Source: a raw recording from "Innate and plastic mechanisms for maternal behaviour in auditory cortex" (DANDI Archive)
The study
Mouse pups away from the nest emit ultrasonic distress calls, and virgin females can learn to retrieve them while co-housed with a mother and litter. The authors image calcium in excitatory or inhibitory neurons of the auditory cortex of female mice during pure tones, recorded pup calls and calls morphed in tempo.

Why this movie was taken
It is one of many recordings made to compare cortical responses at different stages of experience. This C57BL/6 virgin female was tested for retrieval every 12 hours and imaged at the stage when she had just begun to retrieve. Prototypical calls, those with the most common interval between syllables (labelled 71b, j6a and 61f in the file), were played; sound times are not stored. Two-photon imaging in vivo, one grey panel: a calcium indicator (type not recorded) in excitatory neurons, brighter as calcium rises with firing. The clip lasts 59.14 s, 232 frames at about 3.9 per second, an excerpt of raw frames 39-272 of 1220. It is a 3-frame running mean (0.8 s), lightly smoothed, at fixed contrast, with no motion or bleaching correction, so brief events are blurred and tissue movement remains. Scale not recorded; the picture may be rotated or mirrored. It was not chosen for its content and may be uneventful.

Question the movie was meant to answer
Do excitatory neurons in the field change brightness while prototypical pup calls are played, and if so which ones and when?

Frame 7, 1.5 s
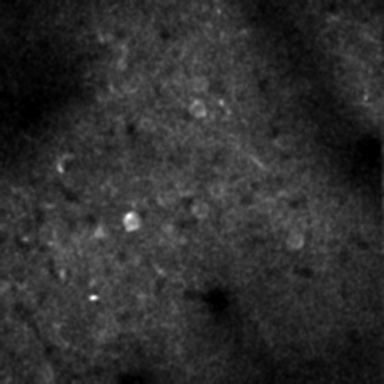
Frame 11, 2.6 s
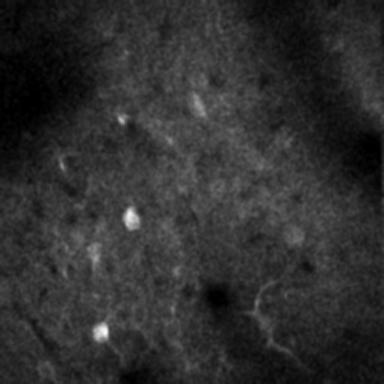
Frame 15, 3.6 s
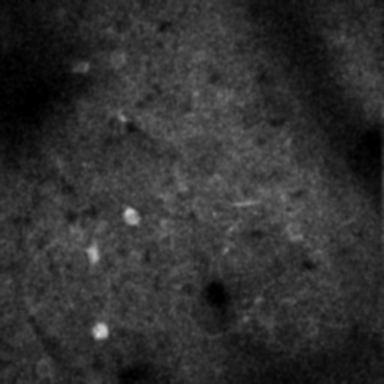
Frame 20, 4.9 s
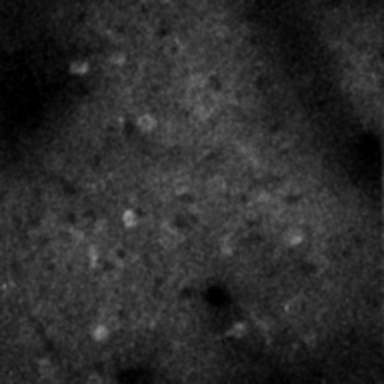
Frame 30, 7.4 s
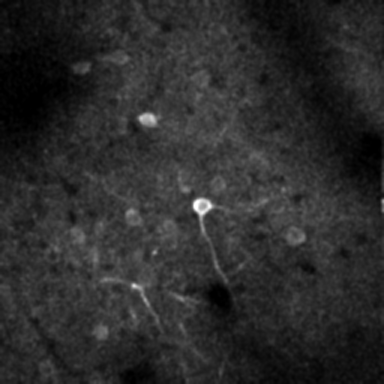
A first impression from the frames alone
Recurrence about every 10 s in a specific set of fine processes. Processes at the left and top glow near 1, 11, 21, 31.5, 41.6 and 51.6 s, while unlabelled gaps keep their pattern in most of these episodes. The earlier analysis reported a 10.2 s repeat stronger than in shuffled data and a similar period in one other recording from this mouse. Participation varies: a small rod at lower left is bright at 1.5 and 11.8 s and present at 32.0 s, but not evident at 21.8 or 42.2 s. The triangular neuron is strong at 11.8 s and weak near 32 s. If sound drives the period, individual processes respond unreliably or adapt. A roughly 0.1 Hz internal or vascular rhythm is the main rival.

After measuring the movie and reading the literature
Cortical glow repeats on a ten-second clock
In three recordings from one mouse, part of the hearing cortex brightens briefly about every 10 seconds, at the same point of a fixed 40-frame cycle, probably because a pup call was played, while mostly different thin nerve fibres light up each time.

The tests that would settle this, alignment to sound times and a silent recording, cannot be run on this material, and vessel diameter was not measured. The link to sound is therefore inferred, in one mouse.

The first reader saw a specific set of thin processes glow about every ten seconds. A recurrence is there, but its strongest carrier is diffuse neuropil. Onsets of thin processes recur at lags near 10.2, 20.7, 30.8 and 41.6 s, yet that does not beat a period scan, and total activity is not periodic.

The archive supplies a better clock. Raw files of 1220 and 1620 frames fit 20 frames plus 30 or 40 trials of 40 frames, or 10.24 s. I inferred this after seeing the lags and tested it on other recordings by raw frame number. Here the left part of the field rises in six of six cycles, by a median 7.6%; the right part in three of six. The map learned here rises on time in six of six cycles of rec_15980984 and in five of five of rec_15980992, both from the same mouse; none of 5000 shuffles did as well. In the latter the evidence is weaker: plain left-side brightness rises in four of five, and without a map p is 0.08.

A free-running brain or vessel rhythm has no reason to keep its phase relative to the start of separate recordings, so it is very unlikely. Motion is not phase-locked and removing it changes little, but a focus shift cannot be excluded. A trigger artefact is also not fully excluded, because the dark area at left brightens too. Against both, thin processes flash in the same window here and in rec_15980984, although not significantly in rec_15980992. Frame averaging cannot create a 40-frame period or a shared phase.

The claim of a specific set is not supported. Of 31 thin sites active in the window, five joined at least twice, and random membership predicts 5.0. The lower-left rod is an exception, firing in three of six cycles, but also twice off phase.

None of three movies from other mice locks at this phase. The nearest paper I opened finds neuropil more reliable than cells in visual cortex; changing ensembles for a repeated sound are known in auditory cortex. The source paper could not be opened; its abstract reports cortical responses to pup calls. What is left is an ordinary kind of result in a new setting, and a proposed trial clock that the stimulus log could check.

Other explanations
1. Internal or vascular rhythm near 0.1 Hz (about 0.03). For: the period lies in that band; vessel diameter was not measured. Against: a free-running rhythm would not keep the same phase relative to acquisition start in three separate recordings, one of them 15 cycles further in.

2. Sound-evoked movement or focus shift brightening one region (about 0.08). It would still be trial-locked. For: no z information; in rec_15980992 evoked and motion maps correlate up to 0.34 in absolute value. Against: no consistent in-plane shift, no phase-locked motion, correlations of 0.04-0.14 in the two prototype-call movies, survival of motion regression, thin-process onsets in the same window.

3. Light leak or electronic trigger artefact (about 0.04). For: the dark area at left rises too, about half as many units as neuropil in this movie and a third in rec_15980984, proportionally more than neuropil (41% and 25%); not resolved. Against: one-sided with an irregular oblique border; small dark holes rise less than neuropil, in proportion to baseline here (8.6 on 88, 16.2 on 168) but less than in proportion in rec_15980984 (7.3 on 114, 22.4 on 220).

4. A trial-locked cue other than the call, such as speaker or equipment noise (about 0.03). Not separable without the log.

5. Chance: under 0.01 for neuropil; the likely reading of repeat membership among individual processes (5 seen, 5.0 expected).

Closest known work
NEAREST: PMC5519560 (passages opened). In mouse visual cortex, neuropil responses to gratings are stronger and more reliable than those of neighbouring cells. Same: reliable diffuse signal over unreliable single elements. Differs: vision, known stimulus times. Left as new: an example in auditory cortex with pup-call playback in one mouse, a one-sided field map shared by three recordings, and a trial clock inferred from file lengths.

PMC12685297 (passages opened): repeated presentation of the same sound activates different neuronal ensembles in mouse auditory cortex. Same: changing membership. Differs: somata, known times.

PMC5614559 (passages opened): thalamic boutons in auditory cortex are locally heterogeneous but coarsely ordered. Same: fine-process auditory signals. Differs: thalamic axons, tones, anaesthesia; here labelling is cortical excitatory neurons.

PMC8387235 (passages opened): bulk photometry shows pup-call-evoked auditory cortex signal growing in co-housed virgins before retrieval onset. Same: aggregate pup-call signal, similar paradigm. Differs: no cellular resolution.

PMC13321355 (passages opened): brain-wide pup-call responses, cites the source study; no matching measurement in the passages read.

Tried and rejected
Against or empty: total active-area onsets at 10 s, p 0.28; 39-frame comb p 0.17 and period scan p 0.58; conservative whole-trace shift test of thin onsets p 0.19 here, 0.03 in rec_15980984, 0.32 in rec_15980992; motion as driver, no phase lock; field-wide neuropil without a map, p 0.0005 here (window chosen on it), p<0.0005 in rec_15980984, p 0.08 in rec_15980992; thin onsets in rec_15980992 p 0.14; thick sites p 0.74, 0.16 and 0.93; repeat membership p 0.60 here and 0.18 in rec_15980984. Other mice at this phase: NV43 rises in 5 of 6 cycles but weakly (p 0.21), NV37 4 of 6 (p 0.47), NV84 2 of 6 (p 0.95).

Nulls: whole-trace circular shifts are conservative for a periodic signal, so an independent shift within each cycle replaced them (a check on). Failures: registration script, large ROI script returned nothing, automatic location of the triangular neuron missed it, so those traces are unused; the rod trace in a check is valid, that in a check is not. Sound identity, adaptation and sound onset cannot be tested without the log.

